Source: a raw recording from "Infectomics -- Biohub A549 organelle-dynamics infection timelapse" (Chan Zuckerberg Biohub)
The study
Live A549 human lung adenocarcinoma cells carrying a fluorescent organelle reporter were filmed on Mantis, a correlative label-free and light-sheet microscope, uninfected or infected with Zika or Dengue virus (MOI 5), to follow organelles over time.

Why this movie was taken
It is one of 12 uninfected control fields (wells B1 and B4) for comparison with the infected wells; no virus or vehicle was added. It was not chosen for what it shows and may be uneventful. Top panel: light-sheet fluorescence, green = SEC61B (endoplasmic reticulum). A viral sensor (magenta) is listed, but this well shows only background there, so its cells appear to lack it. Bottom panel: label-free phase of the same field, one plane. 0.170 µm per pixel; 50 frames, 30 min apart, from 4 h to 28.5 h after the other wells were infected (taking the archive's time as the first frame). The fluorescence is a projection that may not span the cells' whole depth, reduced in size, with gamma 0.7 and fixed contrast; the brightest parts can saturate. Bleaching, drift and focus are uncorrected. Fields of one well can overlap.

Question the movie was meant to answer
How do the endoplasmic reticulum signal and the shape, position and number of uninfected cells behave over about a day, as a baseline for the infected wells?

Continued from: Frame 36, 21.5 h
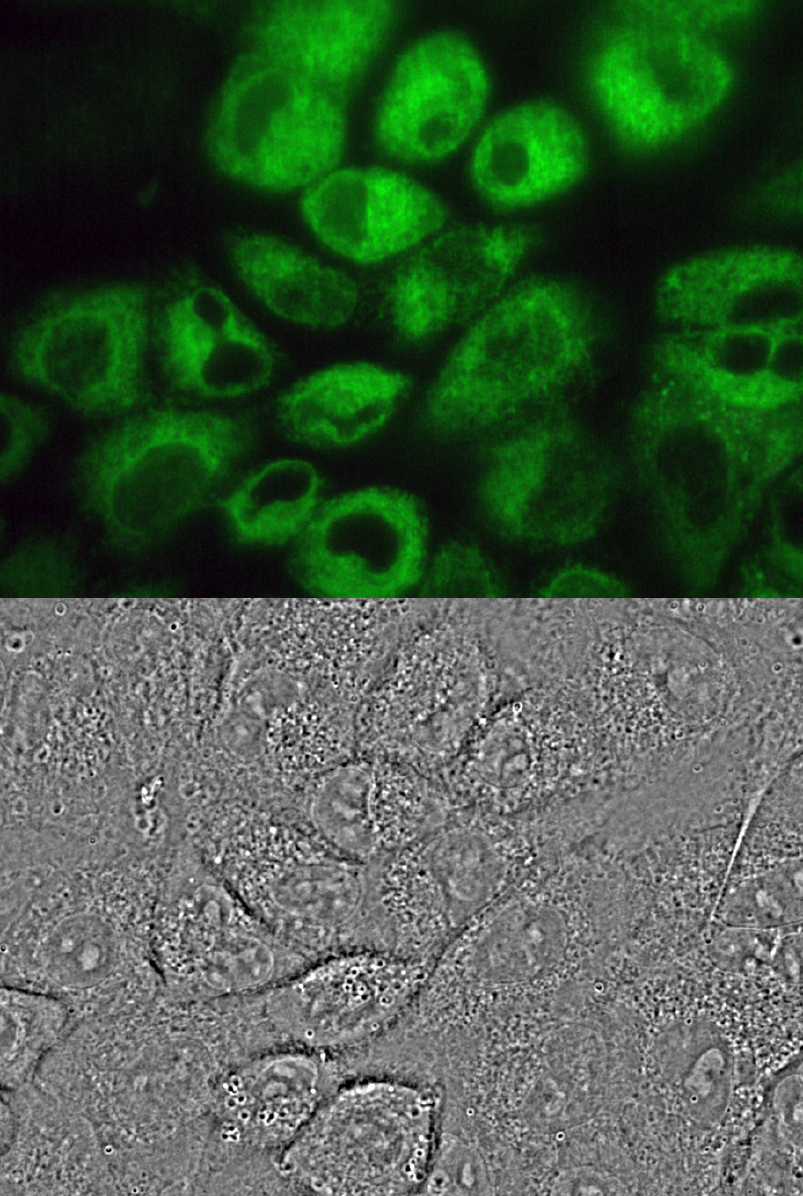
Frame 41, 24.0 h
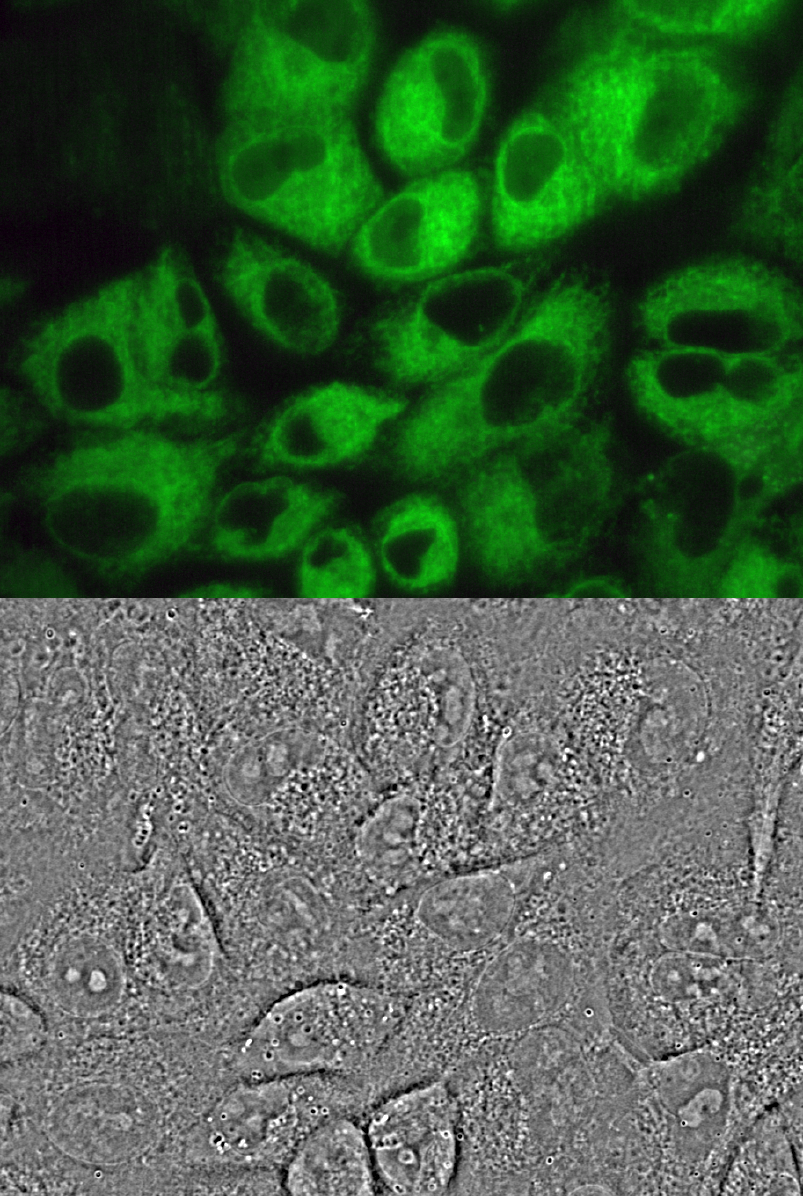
The steep-edged cell at the lower edge divides, so its compaction at 21.5 h was probably prophase rounding. It is a refractile sphere by 22.0 h and two abutting daughters by 22.5 h, each with SEC61B-marked ER around a curved ER-free slit, as expected when ER closes around segregated chromosomes. By 23.0 h these spaces are fuller and rounder, probably through envelope reassembly and nuclear import, but at 24.0 h both daughters are still compact and steep-edged.

The earlier daughter with the crumpled nucleus loses its prominent ER folds after 22.0 h while its cytoplasm spreads and tapers, though a changing sampled level could exaggerate the smoothing. The daughter with two nuclear compartments still shows both at 24.0 h, making slow fusion of the compartments less likely. Near the right margin, another cell's apparently separate compartments now join in a dumbbell, favouring one lobed nucleus there.

The broader networks and clearer nuclei at 24.0 h mainly reflect a lower, sharper plane. No death is evident.

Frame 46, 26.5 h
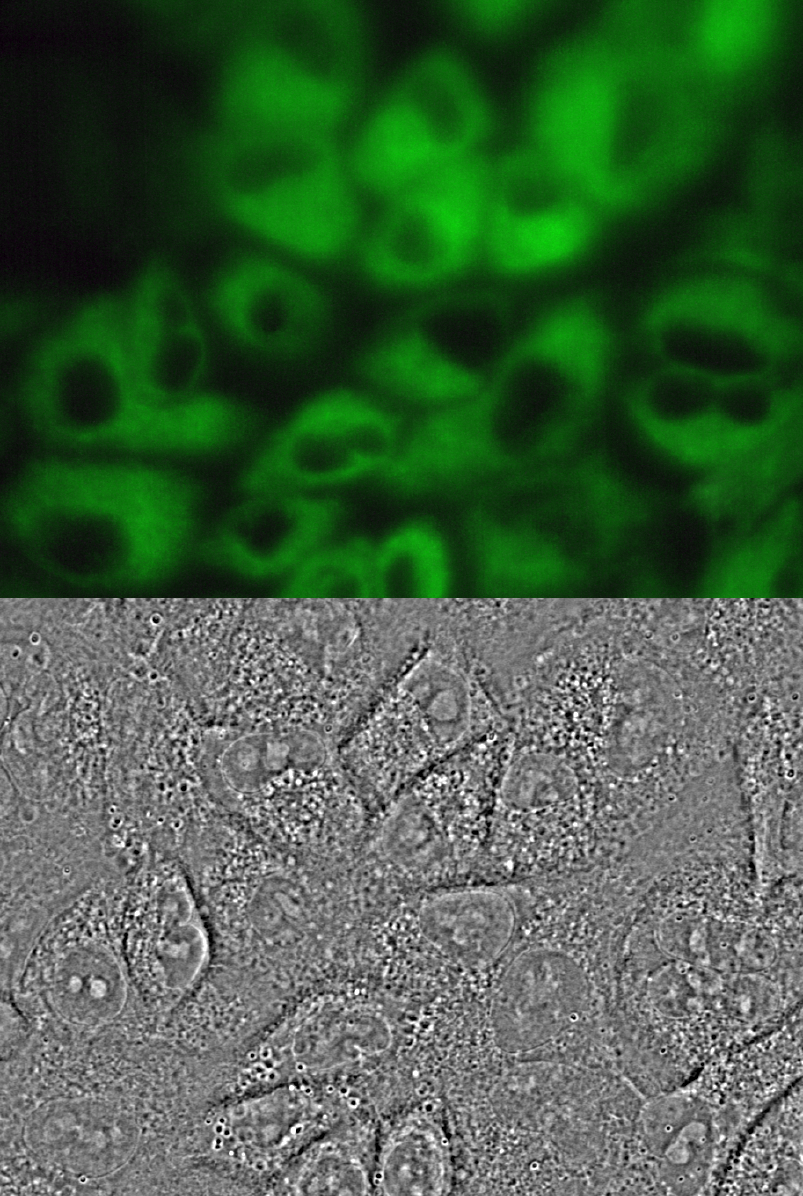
The cells spend this interval in interphase, reshaping and repositioning their nuclei, and no new mitosis or death is evident. The newest daughters at the lower edge keep recovering: the right one's angular, ER-free slit becomes a fuller oval ringed by SEC61B by 25.5 h, probably through nuclear import, while both cells stay compact.

In the upper cluster, one cell's nucleus moves to its upper end by 25.0 h, leaving ER massed below. Its upper neighbour sharpens into a point and then an angular, steep-edged shape. Intact nucleoli favour crowding and cortical tension over mitotic entry.

The lens-shaped cell, probably the daughter with the earlier crumpled nucleus, shows ER pushing into a deep notch by 26.0 h, and phase shows a lobed nucleus at 26.5 h. Its folds were therefore probably not fully smoothed. In the left-hand daughter, the two nuclear compartments appear to open into each other through a narrow neck at 25.5 h. Near the right margin, the dumbbell's lobes look separate again when ER veils one of them, yet phase draws a single outline around both at 26.0 h, so one constricted nucleus cut at a changing level remains likelier than two.

The blur at 26.5 h is defocus, as phase shows nuclei intact.

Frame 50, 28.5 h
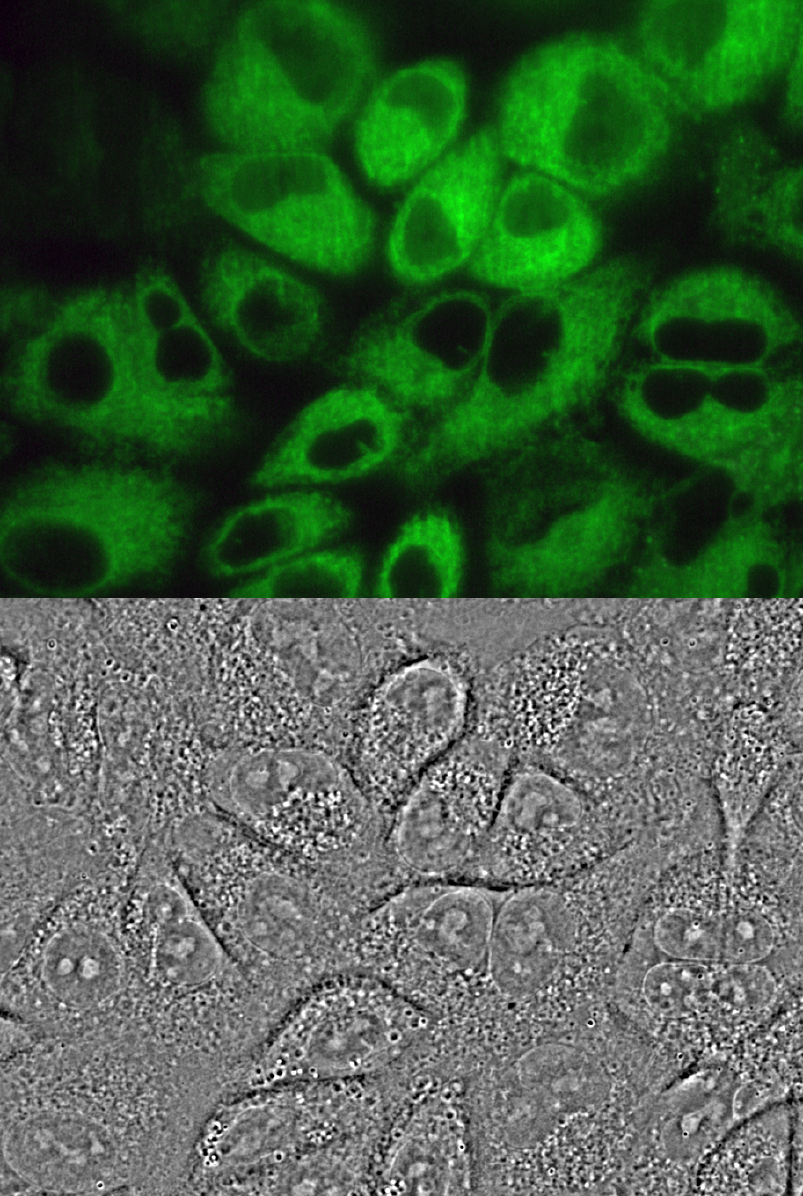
The cells end the day in interphase, still repositioning their nuclei inside continuous ER, with no new mitosis or death evident. In the two central cells, the right nucleus moves up from 27.0 h, elongating as it goes, and by 28.0 h lies beside its neighbour's. SEC61B-marked rims and the phase boundary keep the two apart. Cytoskeletal pulling or crowding probably drives this.

The lens-shaped cell keeps a bent ER spur inside its nucleus from 27.5 to 28.5 h, which strengthens the case for a true envelope invagination. In the left-hand daughter, the two nuclear compartments appear joined at 27.5 h and pinched apart again by 28.5 h. That favours one lobed nucleus over two.

The angular upper cell becomes a steep-edged oval but keeps its nucleoli, so contraction remains likelier than mitotic entry. The large dim cell's nucleus becomes veiled after 27.0 h, probably from a changed sampling level, as phase still shows it.

As a baseline, this field shows repeated division and ER rebuilding without evident lasting ER collapse.

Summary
A549 cells keep a continuous SEC61B-marked ER, joined to the nuclear envelope, while they crawl, change shape and divide. In interphase, ER rims ER-free nuclei and often masses on one side of them. Until 8.0 h cells mainly reshaped and moved; one cell's nucleus travelled about 47 µm between 4.5 and 8.0 h. A round cell at 4.0 h was replaced by two abutting spread bodies at 4.5 h, probably daughters, though division is unproven.

The first division followed from mother to daughters ran from 8.0 to 9.0 h. Others followed at 15.0–16.0, 15.5–16.5, 19.0–20.0 (two neighbours), 19.5–20.5 and 21.5–22.5 h, plus two likely divisions at the field edge between 10.5 and 12.0 h. Spread mothers became spheres, lost visible nuclei and nucleoli, and were paired daughters within about an hour. ER then surrounded narrow slits, probably compact chromatin, which filled out into rimmed nuclei, often within 0.5–1.5 h as daughters re-spread. From 24.0 h, cells stayed in interphase, repositioning nuclei under probable crowding and cytoskeletal force.

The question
The movie answers this partly. Shape and position are clear: cells stay spread and motile, shift their nuclei and round reversibly at division (4.0, 8.0, 20.0, 28.5 h). Number is partial: seven divisions could be followed, two at the field edge and the one at 4.0–4.5 h are likely, and no death is evident, but cells cross the field edge, so no net growth rate follows.

ER organisation is a usable baseline: networks and nuclear rims persist, with mitotic reorganisation and recovery. ER amount is not. The bright end of the SEC61B signal ends about 40% below its 4.0 h level, and falls by about a third in two other uninfected fields, but bleaching, dilution by division and changing sampled level cannot be separated. The dips at 7.0, 16.5–17.0 and 22.5 h occur at the same times in those fields, in two wells, so they are optical; the blur at 12.5 and 26.5 h is shared only within this well.

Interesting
1. Some nuclei stay divided. The left-hand daughter kept two compartments from 20.5 to 28.5 h, seemingly joined at 25.5 and 27.5 h; near the right margin a dumbbell nucleus persists without visible division, inside a single outline in late phase images. Lobed nuclei are likelier than separate ones, with moderate confidence. In the dim lamella cell, by contrast, a separate ER-rimmed hole 3–4 µm wide stays beside the lobed nucleus from 5.0 to 28.5 h, perhaps a micronucleus. Full-depth imaging with chromatin and lamin markers would test these and uneven segregation.

2. ER enters notches and spurs in interphase nuclei (13.5, 20.0, 28.5 h). These may be envelope invaginations, perhaps left by mitotic folding or made by cytoskeletal force. I am fairly confident of notches, less of spurs. Lamin labelling with full-depth stacks, then acute actomyosin or microtubule inhibition, would test this.

3. Granules cluster beside nuclei, often on the ER-rich side, and become commoner: small bright spots in phase rise about 1.8-fold from 8.0 to 28.5 h, and 1.6- to 1.8-fold in two other uninfected fields. They could be lipid droplets or lysosomes accumulating with crowding or medium depletion. The rise is reproducible, but focus, cell thickness and steep edges may contribute. Lipid and lysosome dyes, varied density and medium renewal would test it.

